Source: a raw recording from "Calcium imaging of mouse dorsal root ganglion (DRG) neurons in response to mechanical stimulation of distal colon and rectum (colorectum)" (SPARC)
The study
The authors remove mouse colorectum with its spinal nerves and dorsal root ganglia still attached, keep them in warm Krebs solution, and image ganglion neurons while stimulating the colorectum by distension, by flow along its lining, and with acidic hypertonic or inflammatory solutions. They ask which neurons respond and in which ganglia they lie.

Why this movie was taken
It is one of many recordings made to sample responses ganglion by ganglion, not chosen for its content. It shows an L2 ganglion of a male mouse (22.8 weeks, zymosan group). VGLUT2 sensory neurons express GCaMP6f, brighter when calcium rises. Judging by the file name, the stimulus is probably graded distension (15 to 60 mmHg); onset times are not recorded. Only a small share of a ganglion's neurons serve the colon. Top: widefield fluorescence, reduced in size. Bottom: the same field aligned, showing local rise over baseline relative to surroundings (black none, white 4%), lightly smoothed; it hides field-wide changes, and movement, focus shifts or debris can light it up. 175 frames, 0 to 34.8 s, one in 12 kept, so brief events can be missed. Scale not recorded; the record's frame rate does not fit this file.

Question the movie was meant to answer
Do any neurons in this ganglion change their calcium signal during colorectal distension, and if so where and when?

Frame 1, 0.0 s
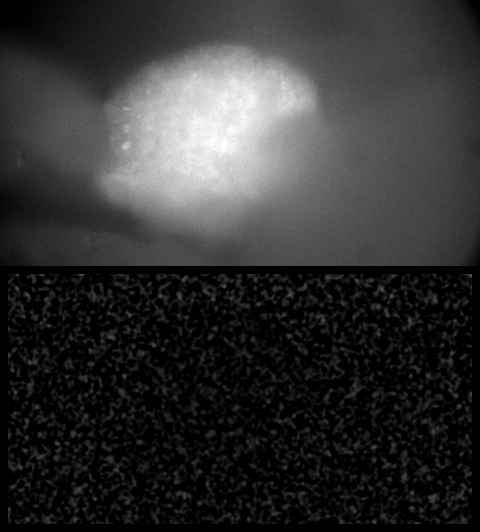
The L2 dorsal root ganglion houses the cell bodies of sensory neurons, each with one axon that splits toward the periphery and the spinal cord. Splanchnic colonic afferents reach thoracolumbar ganglia, but tracing from the mouse distal colon finds them mainly at L6, with a smaller group at T13 to L1 [PMC11263295], so L2 lies at or beyond the edge of that supply and few responders are expected. When the gut wall stretches, mechanosensitive endings depolarise and fire; spikes that invade the soma open voltage-gated calcium channels, and the calcium entering binds GCaMP6f. The ganglion body has no synapses between its neurons, so distension should light up scattered individual somata, not a spreading wave. Graded pressure could separate low-threshold from high-threshold afferents, and zymosan, known from other work to sensitise the colorectum to distension, might lower those thresholds.

At this moment the neurons appear to be at rest. The ganglion glows as a mass of packed, rounded somata, consistent with resting GCaMP6f fluorescence in many VGLUT2 neurons plus out-of-focus light from deeper cells, while the paler tissue beside it is probably nerve or root. A few somata at one edge are brighter, but the rise map shows only fine noise there and elsewhere, so their brightness is not evidence of firing; strong indicator expression, or high resting calcium in stressed cells, could explain it. Whether distension has begun cannot be told.

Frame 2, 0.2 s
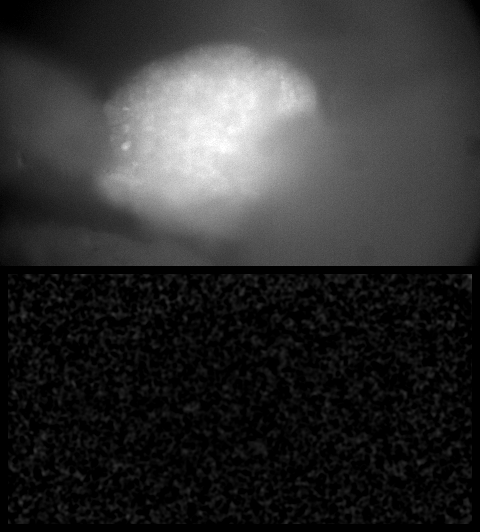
The neurons stay quiet over this fifth of a second: no soma raises its calcium above the noise. The rise map holds only fine, low speckle that partly carries over between neighbouring frames, as expected of a map smoothed in time, and is at least as strong over the dark surround as over the ganglion, so it is camera noise rather than spiking. GCaMP6f in a soma brightens within tens to a hundred or so milliseconds of a spike burst and takes several hundred milliseconds to fade, so a strongly driven neuron should have left a compact, cell-sized spot here; single spikes could still be lost in widefield haze.

The bright somata at the ganglion's edge keep their brightness without appearing in the rise map, which supports a steady difference in indicator level or resting calcium over firing. Either distension has not begun, or it has not yet recruited neurons visible in this ganglion.

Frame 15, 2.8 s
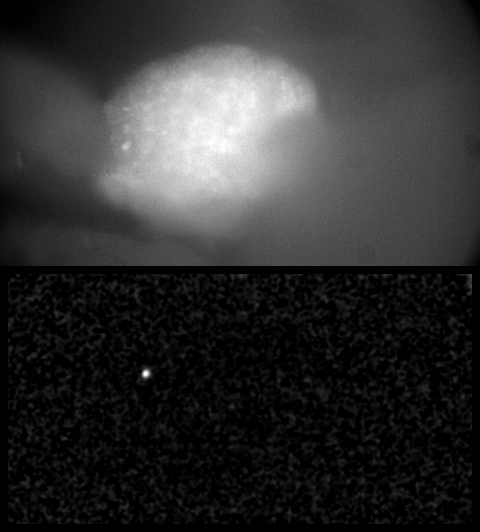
A single neuron is now firing: its soma raises calcium while every other visible cell stays at the noise level. The spot is compact and lies inside the ganglion near its root- or nerve-side edge, close to but separate from the steadily bright somata, so those cells remain silent. It had already made a smaller bout: its calcium emerged at about 0.8 s, peaked near 1.4 s at about 3% above its surroundings and had fallen almost to baseline by 2.0 to 2.2 s. It then rose abruptly from 2.4 s, to nearly 7% and the rise map's ceiling by 2.8 s. A small load that clears, followed by a larger one, fits a few spikes and then a denser train whose calcium adds up faster than the soma removes it.

The ganglion has not moved at all, so neither motion nor a focus change made this spot. The stillness also means there is no mechanical sign that the gut has been inflated. The neuron could still be a colonic afferent recruited by stretch, but without an onset time spontaneous firing, plausible after zymosan, is at least as likely.

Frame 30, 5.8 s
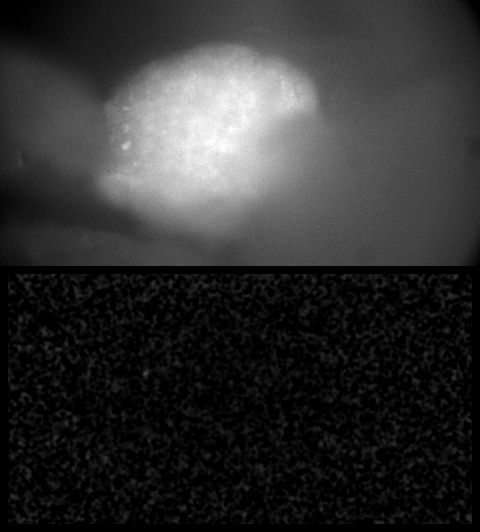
The active neuron has stopped, or nearly stopped, firing, and its soma has almost cleared its calcium load. Its calcium stayed high for more than two seconds: it reached about 9% above its surroundings at 3.8 s, dipped to about 5% by 4.2 s, recovered to nearly 7% at 4.6 s, then fell steadily from 4.8 s to only just above noise now. The dip and recovery mean that spikes kept arriving at an uneven rate, because calcium left by one early burst could only have declined. The smooth fall over the last second fits calcium pumps and intracellular stores removing calcium once spiking ceased, plus the indicator's own unbinding.

The ganglion held still through the whole response, so nothing mechanical accompanies either its start or its end. The ending may have adapted to a held stretch, but a spontaneous burst that ran out needs no extra assumption; without a pressure trace these cannot be separated. No neighbour joined convincingly: one faint spot in the far part of the ganglion around 4 to 5 s stayed close to noise and did not persist. So far the activity remains confined to one cell.

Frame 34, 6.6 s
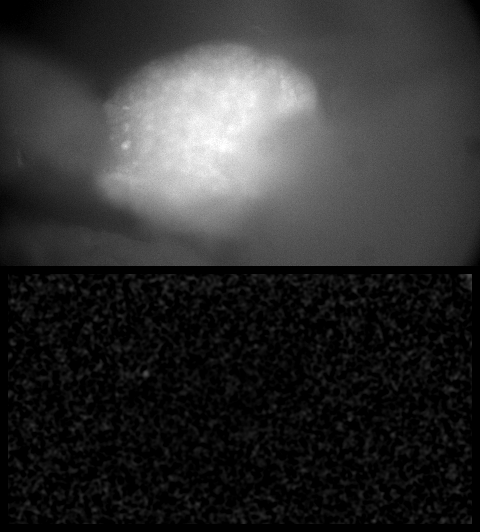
The ganglion itself is now pulled: between 5.8 and 6.4 s it shifts by about a tenth of an active soma's width and stays there, instead of springing back. A pull that is held suits tension carried along the nerve from an inflated colon, so this is probably the first distension step. A second distension run on the same ganglion shows the same held shift at the same time, while a run with flow along the gut lining shows one larger jerk that fades.

The first neuron has not fallen fully silent. Its calcium, just above noise at 5.8 s, climbs to a modest peak around 6.2 to 6.4 s, well below the earlier ceiling, then weakens by 6.6 s. After a pure end to firing, calcium should only have kept falling, so a few further spikes probably reached the soma. The rebound falls close to the pull, so weak recruitment by stretch is possible, but the cell's much larger bout came before any pull, so its firing does not need distension. A focus change could contribute to so small a rise, though the bright edge somata do not light up with it. No other neuron joins.

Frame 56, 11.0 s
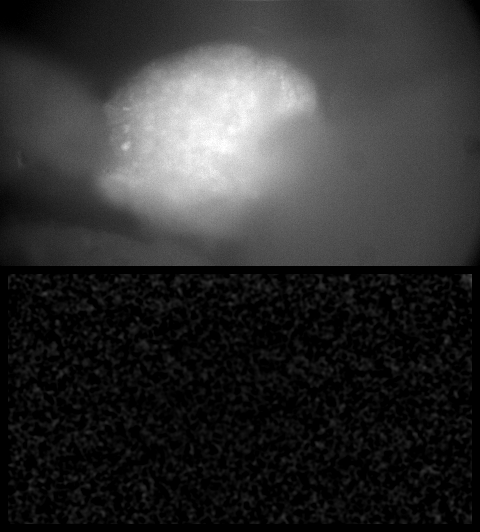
The first neuron has fallen quiet, and its soma is back at resting calcium. After 6.6 s it added one more small load, peaking near 7.2 s slightly above the 6.4 s rebound, so two short groups of spikes followed the main bout. By 8.0 s the signal was close to noise, and from 8.8 to 11.0 s nothing stands out at that place. Such a quick loss is reasonable for a small calcium load once spiking stops, because pumps and buffers have little to clear. Isolated spikes below the noise cannot be excluded.

The ganglion stayed displaced until about 10.2 s and was back at its resting position by 11.0 s. The hold lasts about 4.5 s, close to the 5 s pressure steps used in this group's published preparation [PMC6513768], which strengthens the reading that the gut was held inflated and has been released. If so, no visible neuron fired through the hold: the first cell gave two weak bursts early in it and then stopped, and its strong bout came earlier. The only other candidate is a faint, compact rise among the bright edge somata at 8.2 to 8.6 s, close to noise.

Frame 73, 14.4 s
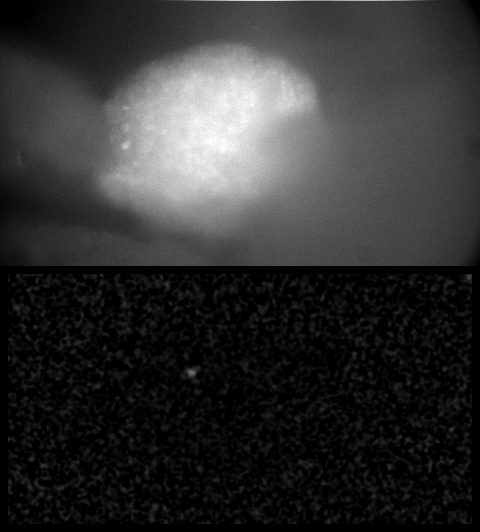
Two more neurons become active after the ganglion is pulled a second time. The pull begins at about 12.2 to 12.4 s and is again held, so this is probably the next distension step. An edge neuron raises its calcium first, from 13.2 to 13.8 s with a peak near 13.4 s, about 2.4% above its surroundings. It sits among the bright edge somata, some four soma widths from the first neuron and at the site of the faint rise at about 8.4 s, so it is a separate cell. A mid-ganglion neuron, deep among the packed somata, emerges from noise at about 13.8 s and carries a compact rise of similar size by 14.4 s. The first neuron stays silent.

Rises of this size and speed fit short spike bursts. The ganglion's position is steady while both cells change, and the brightest edge somata do not light up, so movement is an unlikely cause.

Both cells start after the pull, by about 1 and 1.5 s, so they could be stretch afferents that need time or a higher pressure. The delays are long for the onset of a mechanical step, though, and neither cell fires clearly through the hold so far, so spontaneous bursts remain equally possible.

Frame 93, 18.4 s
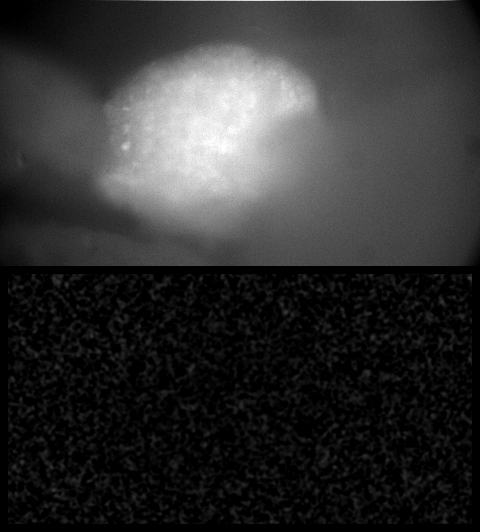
The mid-ganglion neuron fires intermittently, which settles its persistence. Its calcium peaks at about 14.6 s, falls to a weak plateau from 15.0 to 15.8 s, rises again to almost the same level by 16.2 s, and fades through 17.0 s to noise by about 18.0 s. After a single burst calcium should only have declined, so the second rise means a fresh group of spikes.

The first neuron also returns: the spot between this cell and the edge lies exactly where the first neuron was active. It gives a faint rise around 16.0 s and a clear one peaking near 17.6 s, gone by 18.4 s. The two cells nearly coincide at about 16 s, but only the first neuron peaks at 17.6 s, which argues against a shared volley.

The ganglion slides back between about 16.8 and 17.4 s, ending a second hold of nearly 5 s. The mid-ganglion bursts therefore both fall inside the probable distension step, while the first neuron's clearer burst follows its release. One pair of bursts inside one step is weak evidence for stretch sensitivity, because this cell was silent during the step before. Brief bursts like these fit spontaneous firing, or weakly driven afferents, better than strong sustained recruitment.

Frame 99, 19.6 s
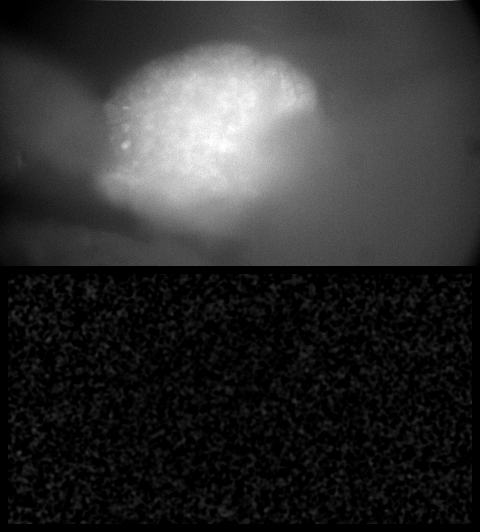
The ganglion is pulled a third time, and no neuron answers. It jumps between 18.6 and 18.8 s, somewhat further than in either earlier pull, and is still displaced at 19.6 s. If this marks another distension step, every visible neuron, including the first, the mid-ganglion and the edge cell, lets its onset pass: from 18.4 to 19.6 s no soma raises its calcium clearly above noise. A low-threshold stretch afferent usually fires hardest as the wall is being stretched, so silence at the onset of a larger pull counts against calling the earlier active cells typical stretch responders.

The quiet also tests the rise map. Neither the ganglion's outline nor the bright edge somata light up during this jump, which again argues that the compact spots seen earlier were not made by movement.

A late response is still possible, since the edge and mid-ganglion cells began a second or more after the previous pull, and sparse spikes would not accumulate detectable calcium. Movement of the tissue is only an indirect sign of pressure, so the step itself is inferred.

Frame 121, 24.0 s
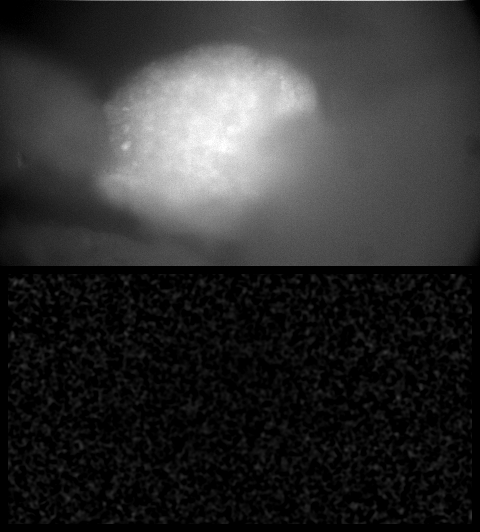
The ganglion's neurons stay almost silent through the rest of the third pull, which is held until about 23.4 s and released by 23.8 s. From 19.6 to 24.0 s no soma builds a sustained calcium rise, so the probable distension step ends with no convincing responder. The mid-ganglion neuron, which had burst twice during the previous step, stays at noise, although brief bursts between sampled frames could be missed.

Two small rises interrupt the quiet. One, from 21.6 to 22.4 s and about 2% above its surroundings, lies among the bright edge somata at the same spot as the 13.4 s rise, so it is probably the edge neuron again and not the first neuron. The ganglion is steady in its displaced position at that moment, so motion does not explain it. The other is a faint rise of the first neuron at about 23.2 to 23.6 s, close to noise and to the release.

A few spikes three seconds into a held stretch are not what a stretch-driven ending should give, since its firing is normally strongest early and then adapts. Slow, irregular bursting that runs by its own clock fits these cells better.

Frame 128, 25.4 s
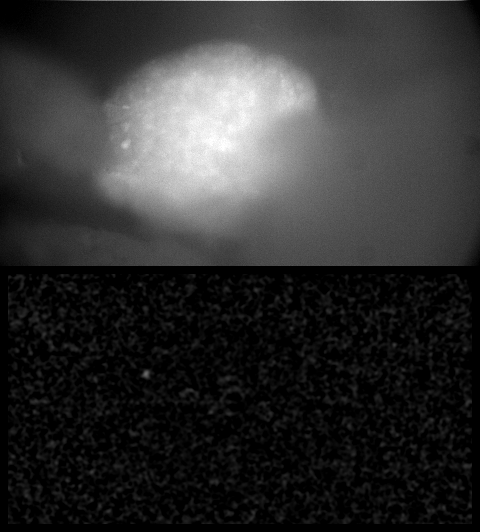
The first neuron is active again as the ganglion receives its fourth and largest pull. Its calcium leaves the noise at about 24.8 s and reaches about 3% above its surroundings at 25.2 s, well below its early response; the spot lies exactly at the first neuron's place. The ganglion is still at rest at 25.0 s, has moved by 25.2 s and goes on moving at 25.4 s, already the largest displacement so far. If this is the highest pressure step, the neuron's rise is close to its onset but appears to begin one or two frames before the tissue moves. That order makes a stretch response doubtful, though smoothing and sparse sampling leave the order uncertain by a few tenths of a second. Calcium that builds over 0.4 s fits a short train of spikes.

Faint arcs that appear in mid-ganglion at 25.4 s are partial rings that stay fixed in the image while the tissue moves under them. They are most likely dust on the optics, not firing somata, and the brighter edge somata stay dark in the rise map.

A high-threshold afferent would keep firing while pressure is held, so persistence is the test.

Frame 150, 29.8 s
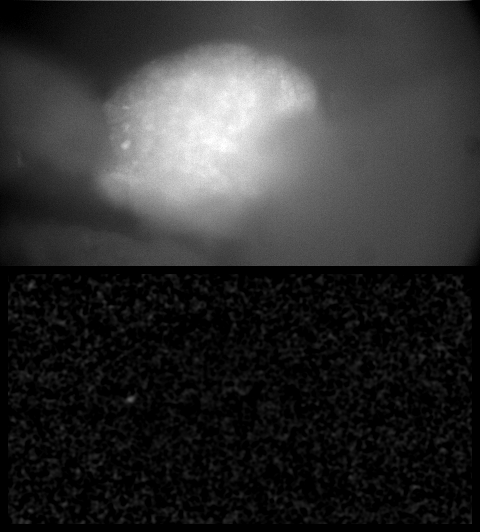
The first neuron fails the persistence test: its calcium is back at noise by about 26.2 s, although the ganglion stays pulled, reaching its furthest displacement near 26 s and still displaced at 29.8 s. A high-threshold stretch afferent should have fired through what is probably the strongest distension step, so a short burst near its start is weak evidence of recruitment.

The edge neuron fires instead, in two separate short bouts. It rises at 26.8 to 27.4 s, peaking near 27.0 s, falls back to noise, and rises again from 29.4 s to a peak of about 3% at 29.6 s, already waning at 29.8 s. The place matches its rises at 13.4 and 22.0 s, about four soma widths from the first neuron and among, but not one of, the brightest edge somata. This repetition at one spot, while the tissue creeps only slowly, supports a real neuron over motion.

Its bouts begin about 2 and 4 s into the hold, so they do not mark the onset of stretch. In a separate recording with flow along the lining this same cell bursts before the flow moves the tissue, so it can fire without either stimulus. The mid-ganglion rings fade as the tissue drifts back, as expected of dust.

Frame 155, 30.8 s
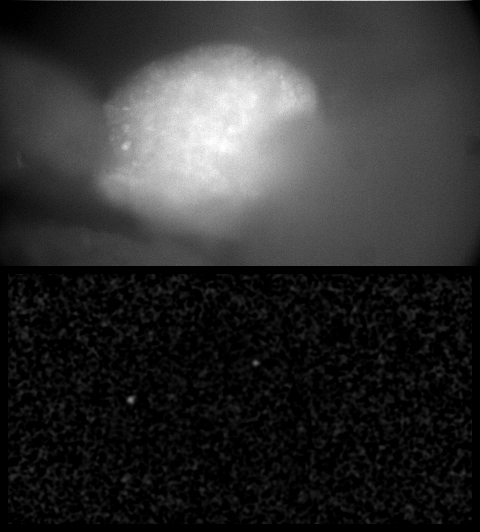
The edge neuron fires again and a second, distant neuron joins it, just after the ganglion has been let go. The tissue slides back between 29.8 and 30.2 s, ending the fourth hold, so these cells become active after what is probably the release of the highest pressure and not at a new step. The edge cell's calcium fades from 29.8 s to near noise by 30.4 s, reappears at 30.6 s and by 30.8 s reaches about 4%, above its 29.6 s peak; this fits another short burst about 1.2 s after the last. The other soma, in the far part of the ganglion, emerges at 30.6 s and is clearly above noise at 30.8 s. It had been silent through all four pulls.

The close onsets could mean a shared drive, such as recoil or a contraction of the gut after release. The edge cell was already bursting before the release, however, so only the far cell is new, and the match may be chance. With no synapses between them and many somata in the way, direct coupling is unlikely. The tissue is back at its resting position, so motion does not explain either spot.

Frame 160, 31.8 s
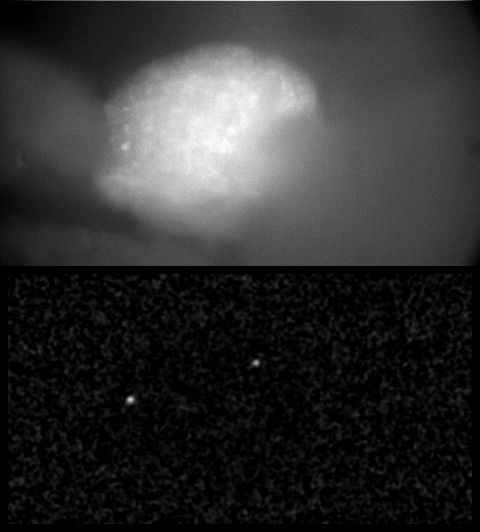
Both neurons keep firing: each soma holds its calcium above noise in every sampled frame for a full second. The edge cell falls from about 4% to 2% between 30.8 and 31.4 s, then jumps to about 6% at 31.6 s and is still high. After one burst its calcium should only have decayed, so a fresh group of spikes arrived around 31.5 s, continuing the bursts about a second apart that began at 29.4 s. The far neuron climbs more gently to about 3% by 31.4 s and then holds, as expected when steadier spiking balances calcium removal.

The ganglion stays at its resting position throughout. If its earlier pulls mark distension, the gut is no longer held inflated, and this firing is not driven by a new pressure step. An after-discharge or a response to unloading is possible for the far cell, which began soon after the release. For the edge cell, continuing spontaneous bursts are simpler, and the different courses of the two cells speak against one input setting both rates. With no movement to speak of, the two fixed, compact spots are calcium signals. No third neuron joins.

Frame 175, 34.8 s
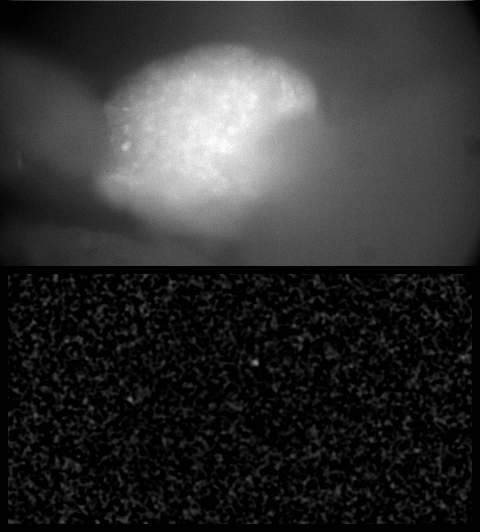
Both neurons stay active for most of this interval but in different patterns, and their calcium is falling as the recording ends. The edge cell fires in bursts: its soma peaks near 7% above its surroundings at 32.4 s, weakens to about 3% by 33.4 s, jumps back to 7% at 33.6 s and falls to between 2 and 3% by the end. That rebound requires fresh spikes. The far cell climbs to 4 to 5%, holds it from 32.4 to 33.4 s, then declines to about 3%, suggesting steadier firing that slows. Neither is back at baseline, though the last frame is noisier.

The ganglion does not move during these 3 s, so nothing suggests that the gut is being stretched again. The opposite changes of the two cells from 33.2 to 33.8 s argue against movement and against one drive setting both rates. Spontaneous bursting suits the edge cell; an after-effect of the last release remains possible for the far one.

Overall, four scattered somata were active, most strongly near 3 s and after 30.6 s. If the four pulls on the ganglion mark the pressure steps, both of those bouts fall outside them, and no neuron fired consistently with the steps.

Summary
Sensory neurons in this L2 ganglion have no local synapses, so each soma reports spikes from its own peripheral endings, or generated locally, as calcium entry that brightens GCaMP6f. Most visible somata stayed quiet while four scattered ones became active at different times. The first, near the nerve- or root-side edge, gave a small rise at 1.4 s and a strong one from 2.4 s, about 9% at its peak, falling by 5.8 s, then smaller ones near 6.3, 7.2, 17.6 and 25.2 s. A mid-ganglion neuron rose at 14.6 and 16.2 s. An edge neuron among the bright somata gave small rises near 13.4, 22.0, 27.0 and 29.6 s, then repeated bursts from 30.6 s to the end, up to about 7%. A far neuron, silent until then, rose from 30.6 s to 4 to 5%. Pumps, buffers and stores probably cleared calcium as spiking slowed. The ganglion was also pulled and held four times, at about 5.8 to 10.4, 12.3 to 17.0, 18.7 to 23.5 and 25.1 to 30.1 s, furthest in the last. This probably marks the four pressure steps reaching the ganglion as tension along its nerve.

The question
Yes, four neurons changed their calcium, but the movie gives no convincing response to distension. If the pulls mark the steps, the first neuron's strongest bout came before any step, the paired activity of the edge and far cells came mainly after the last release, and the third step drew almost nothing. No neuron was consistently more active during the holds than between them. The mid-ganglion cell fired only within the second step, and the first neuron's small rises near the first and last onsets are possible weak responses, but neither pattern was regular. In a second distension run on the same ganglion, pulled at the same times, the first, mid-ganglion and edge cells fired again on a different timetable, and the first two were already active before the first pull. The edge cell also fired before the flow stimulus moved the tissue in another run. Spontaneous firing is therefore the best explanation for most of the activity. It also fits anatomy: tracing from the mouse distal colon labels L6 most and T13 to L1 less, without listing L2 [PMC11263295]. Step timing is inferred from movement, not recorded, and sampling one frame in 12 misses brief events.

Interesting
1. The held displacements may serve as a built-in stimulus marker. They last 4.5 to 5 s, close to the 5 s steps of 15 to 60 mmHg used in this preparation [PMC6513768], repeat every 6.4 s, match in the second distension run, and differ from the single fading jerk in the flow run. Confidence is fairly high that they mark the stimulus, lower that each equals a given pressure. A synchronised pressure trace would settle it.

2. The same three somata fire irregularly in repeated recordings, which suggests a small set of spontaneously active neurons. In other work, peripheral inflammation raised the share of such neurons in a lumbar ganglion from about 10% to 32% [PMC11017743], so zymosan could contribute, but there is no matched control here. Compare unstimulated zymosan and saline ganglia, then block the nerve to see whether firing starts in the periphery or the ganglion.

3. The far neuron was silent through all four pulls, then began within about half a second of the last release and fired for over 4 s. It could be an after-discharge, a response to unloading or gut contraction, or chance; it did not recur in the second distension run, so confidence is low. Repeated single steps with varied release times would test it.

